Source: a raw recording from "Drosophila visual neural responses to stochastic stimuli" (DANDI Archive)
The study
The authors use two-photon microscopy to image neurons of the motion-detection circuit in the optic lobe of living fruit flies viewing visual stimuli. They alter ion channel expression in single cell types and ask how the timing of excitatory and inhibitory inputs relates to the speed tuning of the direction-selective T4 and T5 cells. Mi1 is one of the excitatory inputs to T4.

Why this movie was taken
It is one of many recordings collected to measure the responses of single cell types, with and without manipulation. This is a female control fly with no manipulation listed (Mi1_GC6f). Mi1 neurons express GCaMP6f (grey, brighter when calcium rises; excitation 930 nm). One panel, an excerpt of a longer recording: 195 frames covering 0 to 59.69 s, each the average of 4 raw frames (about 0.31 s per frame, taking the stated 13 Hz; the file also says 3 Hz, thought to be an error), so faster changes are blurred. Light smoothing, fixed contrast, enlarged 2x. The stored frames appear already motion-corrected, so black margins or jumps may occur; bleaching is not corrected. Stripes or uniform flicker are probably stray stimulus light. The stimulus during the clip, scale and orientation are not recorded; no structures are labelled. The clip was not chosen for its content and may be uneventful.

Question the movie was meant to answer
How does calcium in unmanipulated Mi1 neurons change over time during a visual stimulation session, and where?

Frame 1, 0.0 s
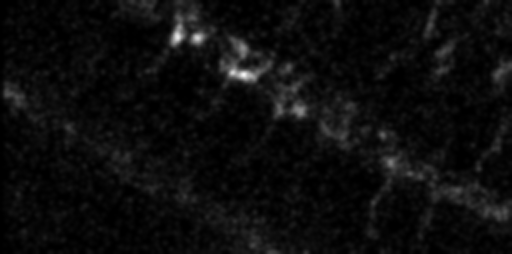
Mi1 neurons repeat once per column across the fly's medulla, each carrying signals from one point in visual space. From other work, each cell sends a neurite through the medulla with arbors mainly in layers M1, M5 and M9-10. Its main input, L1, releases glutamate in the dark and less when light increases, so Mi1 depolarises to brightening and excites T4 dendrites in M10 with acetylcholine. That sign inversion does not rest on one synapse: glutamate-gated and GABA-gated chloride channels both contribute, and ON responses survive when the glutamate receptor GluClα is removed from Mi1 alone [PMC6845231]. Calcium enters as Mi1 depolarises, so GCaMP6f should report these graded ON responses, although the indicator and frame averaging slow them. This control fly shows the unmanipulated behaviour.

Here the arbors of neighbouring columns form a row of separate tufts, some with a thin neurite leaving toward the next layer. A fainter, more continuous band runs parallel, and arbor fragments lie on the opposite side. These are probably three Mi1 arbor layers, with the bright row perhaps M5, but nothing is labelled. The GCaMP6f signal is strongest in two or three tufts at one end of the row and weak elsewhere. Those columns may have higher calcium now, or simply more indicator or a better position in the focal plane; a single frame cannot separate these.

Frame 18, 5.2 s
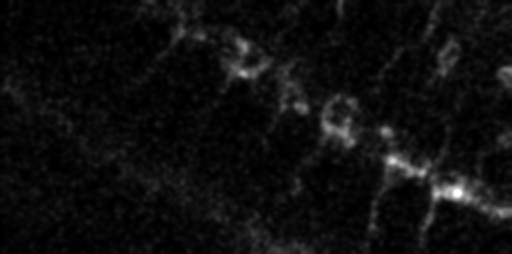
Calcium rises in Mi1 neurons at the end of the row that was dim at the start, about a second after the other end has finished losing it. The outermost end tuft drops within the first second, rebounds briefly at 1.5 s with its neighbour, and reaches its lowest level by 4.0 s. The far arbors stay flat until 4.6 s and then brighten roughly two- to fourfold by 5.2 s, together with their neurites. A ring-shaped tuft between the two groups starts slightly earlier, from about 4.3 s. The initial brightness therefore reflected, at least partly, calcium at that moment and not just indicator level.

The far columns probably received a local brightening: inhibition driven by L1 is relieved, Mi1 depolarises and calcium channels open. Spread into the neurites fits depolarisation of the whole cell. The near-end tufts stay dim meanwhile, which argues against a uniform flash that drives every column alike, but the stimulus is unknown. Tufts keep their positions, so a focal shift is an unlikely cause.

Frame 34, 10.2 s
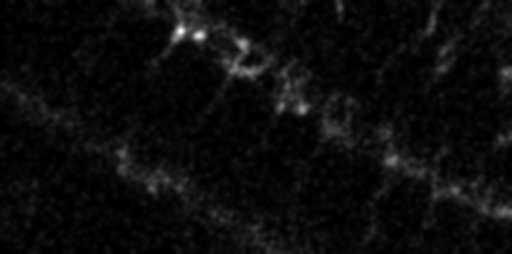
Far Mi1 columns stay active for about five seconds, in three waves, and then fall silent. Calcium peaks at 5.5 s, declines in steps to about 40% of its rise by 7.1 s, climbs again in all three far cells at 8.3 s, strongest in the one at the field edge, and peaks once more at 9.5 s. Between waves the signal stays above the starting level, so these cells kept receiving excitation. At 8.6-8.9 s the inner cell holds more calcium than its outer neighbour, so adjacent cells differ in detail, as expected if each samples its own point in space. By 10.2 s these tufts, their neurites and the nearby ring-shaped tuft have all dimmed, probably because local light fell and inhibition driven by L1 returned, while clearance and GCaMP6f unbinding set the visible decay.

The outermost opposite-end tuft peaks twice, at 7.4 s and again at 9.8 s, and the mid-row varicosity brightens at 7.1, 8.6 and 9.5 s. Patches in the fainter parallel band brighten with both end-tuft peaks, roughly where neurites from this end point. They may be the same cells' M9-10 terminals, where Mi1 contacts T4. The ends therefore overlap in activity, and with tufts in place a focal shift is a weak explanation.

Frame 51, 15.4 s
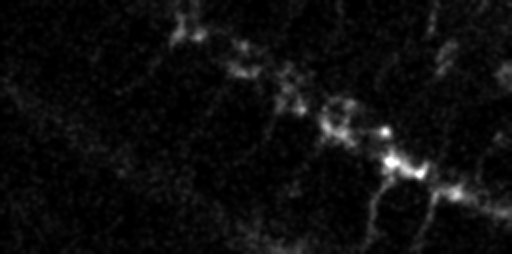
Mi1 neurons along the row fall to a low calcium level for several seconds, and then one group of columns responds strongly. The end tuft that was active at 10.2 s dims by 11.1 s, together with the patches in the parallel band, while its neighbour brightens briefly by itself at 11.4-11.7 s and then falls too. The shared dimming of end tuft and band fits those patches being Mi1 terminals, though it does not prove it. From about 12 to 14.8 s the far cells stay flat, while the end tuft still flickers about twofold, so the two ends are not under one common control.

Between 14.8 and 15.4 s calcium rises about fourfold in the inner far column, less in its outer neighbour, and about twofold in the nearby ring-shaped tuft, with neurites brightening as well. The mid-row tuft gains less and the near-end tufts little, so this is again a local response, probably to brightening in those cells' part of visual space that relieves inhibition driven by L1. The same cells, active from about 5 to 10 s, respond again about 10 s after that first onset, but two events cannot distinguish a repeating stimulus from a random one.

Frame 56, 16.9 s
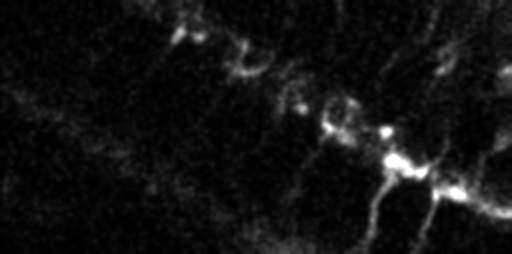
Calcium in the strongly responding Mi1 columns collapses briefly, then climbs to a higher level than before. Their tufts and neurites lose much of their signal by 15.7 s, partly recover by 16.0 s and keep rising to 16.9 s. The outermost opposite end tuft brightens through the dip, peaking at 16.0 s, and its neighbour follows by 16.6 s, so excitation light did not simply fall. Local light may have dropped briefly, restoring inhibition driven by L1, but so fast a fall could also be a momentary tissue shift.

The sustained rise is better evidence of depolarisation. The column beside the ring-shaped tuft recovers first, while its outer neighbour brightens strongly only from 16.6 s, probably because their points in space brightened at different times. Thin neurites also become visible on the other side of these tufts, one leading to an arbor fragment that brightens too. This supports the earlier guess that those fragments are another arbor layer of the same cells, with calcium rising along much of each Mi1 neuron. Both ends of the row are active together here.

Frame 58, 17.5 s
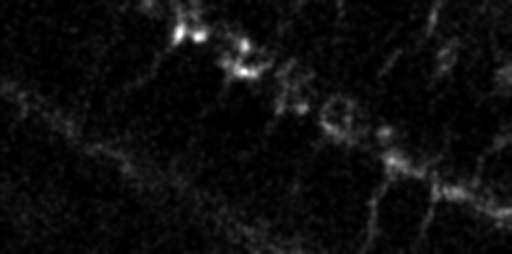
Activity swaps ends of the Mi1 row within about 0.6 s. Calcium falls several-fold in the strongly responding columns, their neurites and the adjoining ring-shaped tuft. The outer neighbour has lost much of its signal by 17.2 s, while the inner column keeps a bright core until then and dims by 17.5 s. Local light has probably dropped, so L1 again inhibits these cells through glutamate; calcium entry stops, and clearance plus GCaMP6f unbinding shape the decay.

Meanwhile, calcium rises in the two tufts at the opposite end, most clearly by 17.5 s, and a neurite from the end tuft becomes easier to follow. The parallel band follows the same swap, brightening on the side these neurites head toward and fading near the declining columns' side. This strengthens the guess that it contains Mi1 terminals. The columns in between show no matching rise, so a single bright edge sweeping along the row is unlikely, though frame averaging could hide a fast one.

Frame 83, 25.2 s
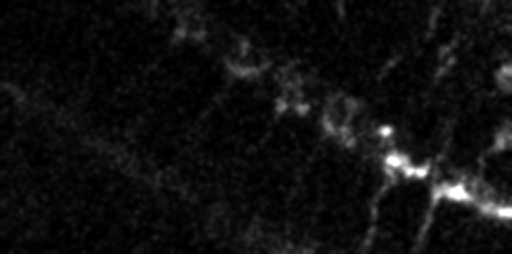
Mi1 columns at the far end of the row respond strongly for a third time. The opposite end tufts lose their calcium by 18.8 s, while both far columns and the ring-shaped tuft hold a moderate signal until about 19 s, then dim by 20.0 s. At 21.5 s a mid-row column rises to a clear peak with little change in its neighbour, so columns quiet in the earlier swaps can also respond. Far activity is low through 24.6 s. By 25.2 s calcium has risen several-fold in both far columns and in their neurites, and an arbor fragment nearby brightens too; the ring-shaped tuft rises less. Probably local light rose and relieved inhibition driven by L1.

Far activity began near 5, 15 and 25 s, and both earlier times it lasted until about 10 or 19.5 s before a quiet gap of about 5 s. A repeating stimulus with roughly 5 s of drive and 5 s of rest now looks more likely. The end tufts, however, were bright at 10.2 s and dim at 20.0 s, so they do not follow the same cycle. Recovery to a strong response also argues against lasting bleaching or damage in these cells.

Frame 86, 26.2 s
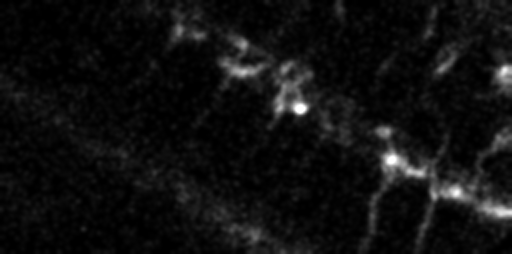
Calcium begins to leave the far Mi1 columns while the mid-row cell and one neighbour toward the opposite end activate. The outer far column weakens first, by 25.8 s, and the inner one mainly by 26.2 s; both stay well above rest, a gentler decline than the swap near 17 s. Probably their local light is falling at different times and L1's glutamatergic inhibition is returning, or the responses are adapting.

The mid-row tuft brightens from 25.5 s, most strongly in one compact varicosity, and its neighbour follows more gradually. The ring-shaped tuft between the two active groups dims instead, so excitation does not simply spread from column to column; separate local inputs fit better. Patches of the parallel band rise roughly where the mid-row neurites head, again consistent with Mi1 terminals.

A neurite now runs clearly through the row beside the outer far column to the other side, strengthening the case that one Mi1 cell links these layers.

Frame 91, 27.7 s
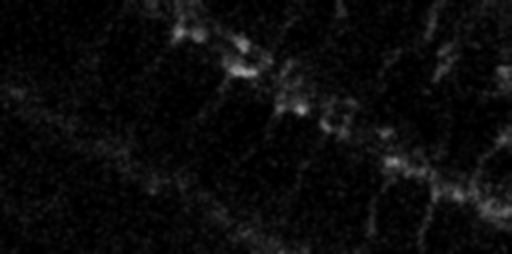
Mi1 columns along the whole row are briefly active together, then lose calcium at different times. At 26.5 s the inner far column rises to its brightest level of this interval, so the decline I described at 26.2 s was only a short dip in that cell. The mid-row and opposite end tufts are also bright by then, and the ring-shaped tuft rises weakly. The seesaw between ends is therefore not a fixed rule: probably local light increased at many points, relieving these cells of L1's glutamatergic inhibition.

The inner far and mid-row columns fade clearly by 27.1 s, while the outer far column dips at 26.8 s, partly recovers, and falls mainly between 27.4 and 27.7 s. By then the far neurites are dim too, and the end tufts have faded less. Staggered timing suggests separate inputs falling and calcium being cleared, although a slight focal shift could contribute to the shared brightening and the last, row-wide drop.

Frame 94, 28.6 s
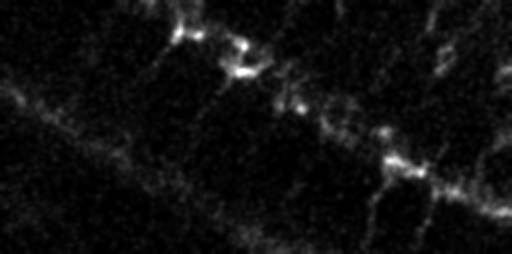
Mi1 neurons at both ends of the row take up calcium again, one column after another. The outermost end tuft brightens first, by 28.0 s, and its neighbour follows by 28.3 s. The inner far column climbs more gradually from 28.0 to 28.6 s, along with its neurite, and its outer neighbour rises less. The mid-row varicosity dips at 28.0 s and then rises, while the ring-shaped tuft stays dim, so the activation skips columns rather than passing along the row. Probably light rose at separate points at different times, locally relieving inhibition driven by L1. The unequal changes make focal shift alone unlikely, though it may sharpen some arbors.

The parallel band brightens with the first end tuft, on the side its neurite heads toward, and this neurite becomes clear by 28.3 s. The matched onset again supports Mi1 terminals there, where calcium would drive acetylcholine release onto T4. The band loses about 40% of its rise by 28.6 s while the tufts stay bright, so the layers may not follow identical time courses.

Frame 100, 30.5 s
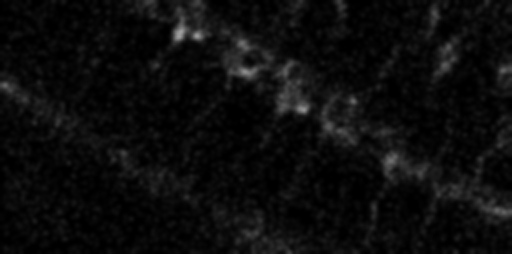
Calcium peaks once more in the far Mi1 columns and then drains within about 0.6 s, while the end tufts have already fallen. Both end tufts dim sharply by 28.9 s, the second then holding a moderate level for about a second. The inner far column dips slightly, then climbs to a peak at 29.5 s together with its neurite and the small varicosity beside it, which probably belongs to the same cell. An arbor fragment on the opposite side brightens too. All are much dimmer by 30.2 s. Probably local light rose and then dropped, so inhibition driven by L1 returned and calcium entry stopped; the visible fall includes clearance and GCaMP6f unbinding. This fall also ends about 5 s of far-column activity that began near 25 s, as the earlier active spells ended near 10 and 19.5 s.

The ring-shaped tuft rises modestly around 29.2 s and the mid-row tuft fluctuates without a matching peak and fall, so the far drop is local. The end tuft partly recovers by 30.2 s, but the parallel band's nearest end brightens from 29.8 s. That part may therefore include terminals of Mi1 cells outside the field.

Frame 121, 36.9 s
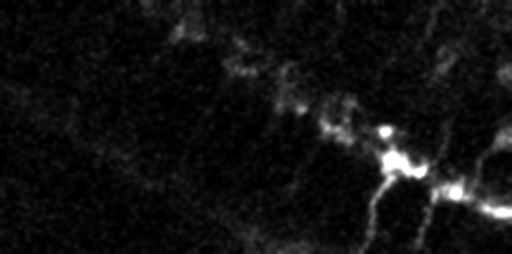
Mi1 columns become active in two separate places. After a quiet spell at 31.4 s, the second tuft from the near end takes up calcium by 31.7 s, peaks at 32.0 s and declines slowly. Its neurite becomes visible, and the stretch of parallel band it points toward brightens with it, most at 32.6-32.9 s. The outermost end tuft then peaks separately at 33.5 s, with its own neurite and another small gain in the band; all fade by 34.8 s. The slower band may therefore sum the terminals of both cells, probably in M9-10, where they would excite T4.

The far columns then respond. The inner cell and its varicosity lead from 35.1 s, while the outermost arbor is still dim; by 36.9 s all are intensely bright, along with their neurites and an arbor fragment opposite. The display clips here, so the peak is underestimated. Probably local light rose, relieving inhibition driven by L1. The ring-shaped tuft gains only modestly and the near-end tufts dim. The band stays faint, probably because these neurites leave the field before reaching it.

Onsets near 5, 15, 25 and now 35 s, each earlier one lasting about 5 s and followed by about 5 s of quiet, strengthen the idea of a 10 s cycle. The near-end cells fired during the quiet phase, so they do not follow it.

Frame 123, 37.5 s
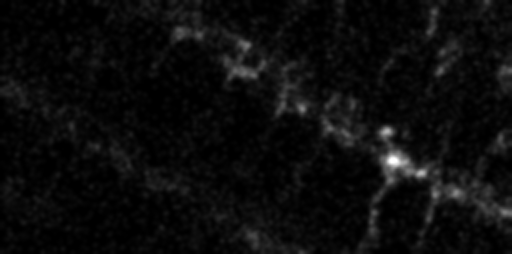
Calcium drains from the far Mi1 columns within about 0.6 s of their strongest response, and the outer cell empties before the inner one. By 37.2 s the outer arbor has already lost much of its signal while the inner tuft still clips the display. By 37.5 s the outer arbor keeps about a fifth of its rise, but the inner tuft keeps about two fifths, with a bright core. Probably light dropped at both points, so inhibition driven by L1 returned and calcium channels closed. In other neurons GCaMP6f decays over a few hundred milliseconds, so entry may have stopped almost at once.

The varicosity fades with the inner tuft, and the arbor fragment opposite fades too, as expected if each shares a cell with these arbors. The outer cell's neurite keeps about half of its rise and so fades less steeply than its tuft, perhaps because calcium rose less there; the inner cell's neurite and tuft fall by similar fractions.

The ring-shaped tuft also dims. The near-end tufts and the parallel band stay low, so the far cells empty without activity moving to the other end.

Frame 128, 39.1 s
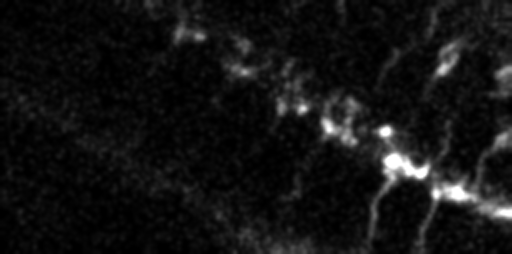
Far Mi1 columns hold a partial calcium level, empty briefly and then refill abruptly. The inner cell stays near half of its earlier peak until 38.2 s, falls to a low at 38.5 s, recovers partly by 38.8 s, and by 39.1 s its tuft and varicosity clip the display: about threefold in two averaged frames. The outer cell rises with it, unlike their staggered decline, so both points probably brightened almost together, relieving inhibition driven by L1. Their neurites and arbor fragments opposite brighten too, as expected if depolarisation opens calcium channels along much of each cell.

The ring-shaped tuft starts slightly earlier, by 38.8 s, and now responds clearly. The mid-row tuft gains only modestly and the near-end tufts show no matching surge, so the response remains local.

In between, the outermost near-end cell alone peaks briefly at 38.2 s, with its neurite and a small gain in the band beneath. The second strong far response comes only about 2 s after the last, but still within about 5 s of the onset near 35 s. It therefore fits one longer spell of drive with ups and downs, like those that began near 5, 15 and 25 s, and not a break in the cycle.

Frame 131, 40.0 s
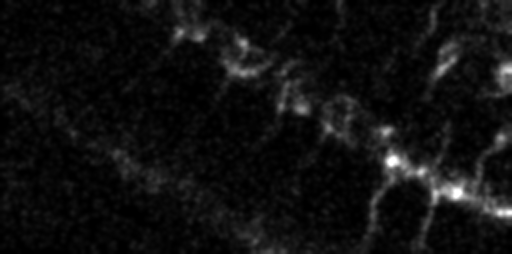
Calcium leaves the inner far Mi1 cell in two phases, a sharp loss by 39.4 s and then a slower decline, so its main varicosity is still bright at 40.0 s. The drop at 37.5 s was faster and more complete. Local light may have fallen only partway this time, or the response is adapting to steady light; either would leave some calcium entry to offset clearance. The outer far cell instead dips at 39.4 s, partly recovers by 39.7 s and then holds, so the neighbours part ways again after brightening together. The ring-shaped tuft drains steadily toward rest.

Meanwhile, the second near-end cell takes up calcium gradually from 39.7 s, and its neighbour gains a little. Their neurites become traceable, and the stretch of parallel band on their side brightens as the band's far part fades, again consistent with Mi1 terminals there. Opposite the row, one arbor fragment brightens while others dim, so these fragments probably belong to several Mi1 cells.

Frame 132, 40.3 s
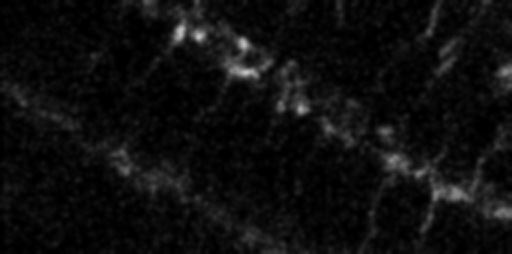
Activity swaps ends of the Mi1 row within one averaged frame. The slow phase in the inner far cell ends in a steep loss: its bright varicosity falls to a diffuse, moderate level. The outer far cell, which had been holding, drops with it, so the neighbours that parted at 39.4 s now lose calcium together. Probably drive ended at both points and inhibition linked to L1 returned; some signal remains, as expected if clearance and GCaMP6f unbinding are unfinished. The outer cell's neurite dims less than its tuft, but the inner cell's neurite falls as steeply as its tuft, so the compartments do not follow one rule. The ring-shaped tuft fades too. The loss comes about 5 s after the onset near 35 s, the same length as the earlier active spells.

Meanwhile, the outermost near-end cell brightens clearly in its two varicosities and its neighbour gains further, while the mid-row tuft changes little. The parallel band rises most on the side their neurites head toward, again fitting Mi1 terminals.

The opposite arbor fragment that had brightened now dims and looks broken into streaks, so slight tissue movement may exaggerate the far drop. It explains the near-end gain less easily.

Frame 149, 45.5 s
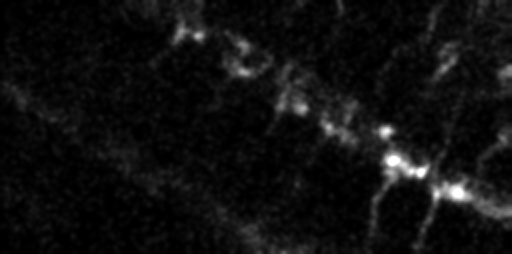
Mi1 activity at the near end finishes, the far cells stay quiet for about 5 s, and then they respond again. The second near-end cell peaks first, at 40.6 s, and the outermost one at 41.2 s with its neurite. The parallel band brightens along its near part, peaks with the outermost cell and falls with it by 42.2 s, another matched rise and fall that fits Mi1 terminals. The far cells meanwhile drain to a low level with tufts still in place, so calcium loss, not movement alone, explains their drop at 40.3 s.

From 42.2 to 44.9 s most columns stay low, but the mid-row varicosity climbs to a clear peak at 44.0 s. The stretch of parallel band its neurite heads toward brightens over the same second and remains raised, so this cell too probably has terminals there. By 45.5 s both far cells and the inner cell's varicosity have risen several-fold, clipping the display, and their neurites brighten too. The near-end tufts gain little. Probably local light rose and relieved inhibition driven by L1.

This fifth onset near 5, 15, 25, 35 and now 45 s strengthens the case for a 10 s cycle of about 5 s far activity and 5 s quiet. The near-end and mid-row peaks in the quiet phase show that not every column follows it.

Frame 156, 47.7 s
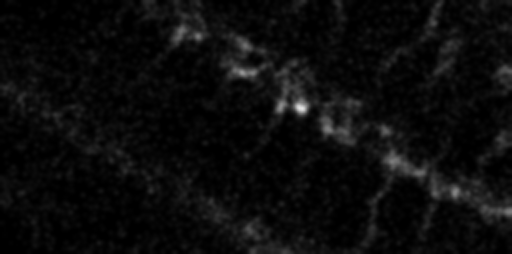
Far Mi1 columns hold high calcium for about 1.6 s, then empty within about 0.6 s. The inner cell dips at 45.8 s and refills to a peak at 46.5 s, while the outer one stays high until then and declines. GCaMP6f decay alone could not sustain this plateau or the refilling, so calcium entry probably continued while local light stayed high and inhibition driven by L1 low. By 47.4 s the outer cell has lost most of its signal and the inner cell and its varicosity only slightly less; all are low by 47.7 s. Inhibition probably returned at nearly the same time.

A further arbor at the field edge, with its own neurite to the opposite side, peaks at 47.1 s and stays brighter than the outer cell at 47.4 s. It is probably a third Mi1 cell with a separate input.

The ring-shaped tuft responds strongly, reaching its highest level so far at 46.5 s together with the inner far cell, and fades by 47.7 s, just as the mid-row varicosity brightens. Neighbouring columns can thus share a drive that more distant ones do not. The near-end tufts change little and only the band's far part stays raised, so this is not a full swap of ends.

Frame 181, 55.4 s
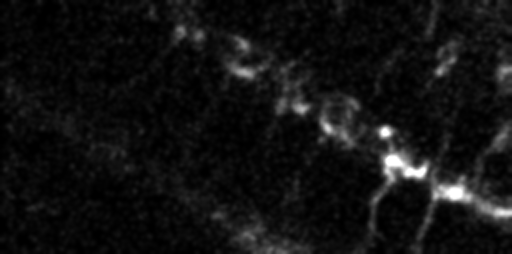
Far Mi1 columns respond twice, with a quiet phase between. By 48.6 s both far cells and the third cell at the field edge refill with calcium along with their neurites, so the emptying at 47.7 s was only a pause within the active spell that began near 45 s. The second near-end cell rises then too, and the band's far part brightens sharply. The far cells are low by 50.2 s.

At 51.4-52.0 s the outermost near-end cell and, first, the mid-row varicosity brighten while the far cells stay dim, then both fade. The parallel band's near part does not brighten with this end-cell peak, unlike on earlier occasions. Terminals may have been outside the focal plane, or the weaker response may not have raised their calcium visibly.

The inner far cell and ring-shaped tuft show a brief bump at 54.2 s that is gone by 54.8 s. The main response begins at 55.1 s, and by 55.4 s all three far cells are intensely bright, with neurites and opposite arbor fragments, probably because local light rose and relieved inhibition driven by L1. This sixth onset near 5, 15, 25, 35, 45 and 55 s makes a 10 s cycle of about 5 s activity and 5 s quiet likely. The undiminished response again argues against serious bleaching.

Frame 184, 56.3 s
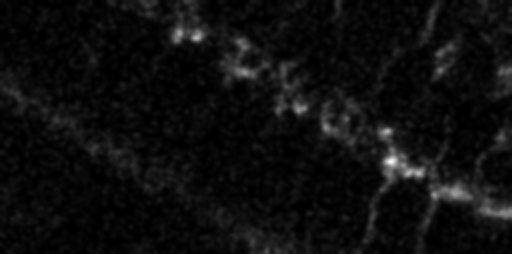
The far Mi1 cells begin to lose calcium together, while the outermost near-end cell takes it up. Both main far cells stay near the display ceiling through 55.7 s, then fall to about two fifths of their rise over the next two averaged frames. By 56.3 s the outer cell is dim and diffuse, while the inner cell and its varicosity keep a brighter core. The third cell at the field edge drops mainly by 56.0 s and then levels off, so some calcium entry may continue there. Probably local light fell at nearly the same time, so inhibition driven by L1 returned and clearance outpaces entry. Their neurites lose calcium by about the same fraction as the tufts, as expected if the whole cell repolarises together, and the ring-shaped and mid-row tufts also fade.

The outermost near-end cell brightens by 56.3 s in both varicosities, without a clear gain in its neighbour. The parallel band strengthens on that cell's side and weakens at its far part, again consistent with Mi1 terminals. These opposite changes make a general loss of focus unlikely.

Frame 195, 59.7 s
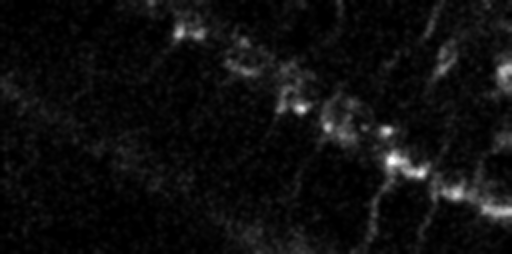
The far Mi1 columns rebound, empty and refill once more while the near end peaks between. The inner far cell and the third cell at the field edge brighten again at 56.6 s, then the inner cell falls in steps and both main far cells are low by 58.2 s. Meanwhile the outermost near-end cell brightens to 57.5 s, dips at 57.8 s and peaks at 58.5 s with its neurite. The near part of the parallel band brightens too, but already at 58.2 s, before the tuft recovers, so it probably holds terminals of this cell and of others outside the plane; all fade by 59.1 s. By then both main far cells have refilled partly, within about 0.6 s. They dip at 59.4 s and recover by 59.7 s, while the third cell and an arbor fragment opposite climb to their highest level of this interval. Probably light rose locally, relieving inhibition driven by L1. The ring-shaped tuft recovers modestly, with a neurite now traceable.

This late rise belongs to the active spell that began near 55 s. In all six cycles the far cells were active for about 5 s and quiet for about 5 s, with ups and downs inside each spell that varied from cycle to cycle. A stimulus shown in 5 s bouts probably drives them; the near-end cells do not share this rhythm.

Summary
Mi1 neurons carry brightening signals, one cell per column, from the outer medulla to T4. From other work, light reduces L1's glutamate release, inhibition of Mi1 falls, calcium enters and acetylcholine excites T4; GABA also contributes to the ON response, which does not depend on GluClα in Mi1 alone [PMC6845231]. GCaMP6f reports the calcium step only; the light and transmitter steps are inferred here.

The far cells followed a clear 10 s cycle: active for about 5 s (5-10, 15-19.5, 25-30, 35-40, 45-50 and from 55 s) and quiet for about 5 s between, with mean signal about 2.6 times higher when active. Within each active spell calcium rose and fell several times, often within about 0.6 s, in a pattern that varied between spells. The ring-shaped tuft followed the same cycle more weakly. The near-end cells did not: they were equally active in both phases, for example at 32.0, 33.5 and 41.2 s. The mid-row cell rose in both (21.5, 26.5, 44.0 s). Calcium also rose in neurites, opposite arbor fragments and the parallel band, which probably holds M9-10 terminals. Resting and peak levels of the far cells did not decline over the minute.

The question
The movie answers this partly. It shows that calcium in unmanipulated Mi1 cells rises and falls repeatedly, locally and several-fold, mainly in the row of arbors but also in neurites and probable terminals. The contrast between 36.9 s (far end bright), 41.2 s (near end and parallel band bright), 44.0 s (mid-row) and 30.8 s (mostly low) shows where; 36.9-37.5 and 45.5-47.7 s show rapid and sustained time courses. The alternation of 5 s activity and 5 s quiet suggests a stimulus shown in bouts that reaches the far cells' part of visual space. A 10 s rhythm is also clear in recordings from two other control flies and weaker in a third, but absent in a fourth. Without the stimulus record, response delay, ON preference and receptive fields cannot be measured. Frame averaging blurs kinetics and display clipping hides peaks; measured movement in the plane is small, but shifts in depth remain possible.

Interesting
1. Neighbouring far cells mostly rose and fell together (correlation about 0.84 within active spells), yet sometimes parted, as at 37.2-37.5 s. Shared drive to adjacent points in visual space with small local differences, or cell-specific adaptation, could explain this. I am confident of both observations, not of the cause. Mapping each cell's receptive field, then flashing its centre, would separate the explanations.

2. The near-end cells ignored the 10 s cycle, yet the outermost one tended to rise about 1.5 s after the far cells (correlation about 0.4, and none without delay). They may view a region outside the main stimulus, be partly spontaneous, or receive surround inhibition that lifts when far drive ends. Simultaneous activity at 26.5 s argues against strict antagonism, so confidence in inhibition is low. Stimulating one region alone while imaging the other, with and without blocking inhibitory receptors in Mi1, would test it.

3. Successive stretches of the parallel band followed successive tufts of the row: the outermost near-end cell, its neighbour, the mid-row cell and then the ring-shaped tuft (correlations about 0.65 to 0.9). This ordered match is the best evidence that row and band are layers of the same columns. The match was not perfect: the band faded while tufts stayed bright at 28.6 s and did not follow the near-end peak at 51.7 s. Calcium may differ between compartments, affecting output to T4, but focus and unseen cells could also contribute. Fast volumetric imaging of single labelled Mi1 cells with calcium and voltage indicators would test this.

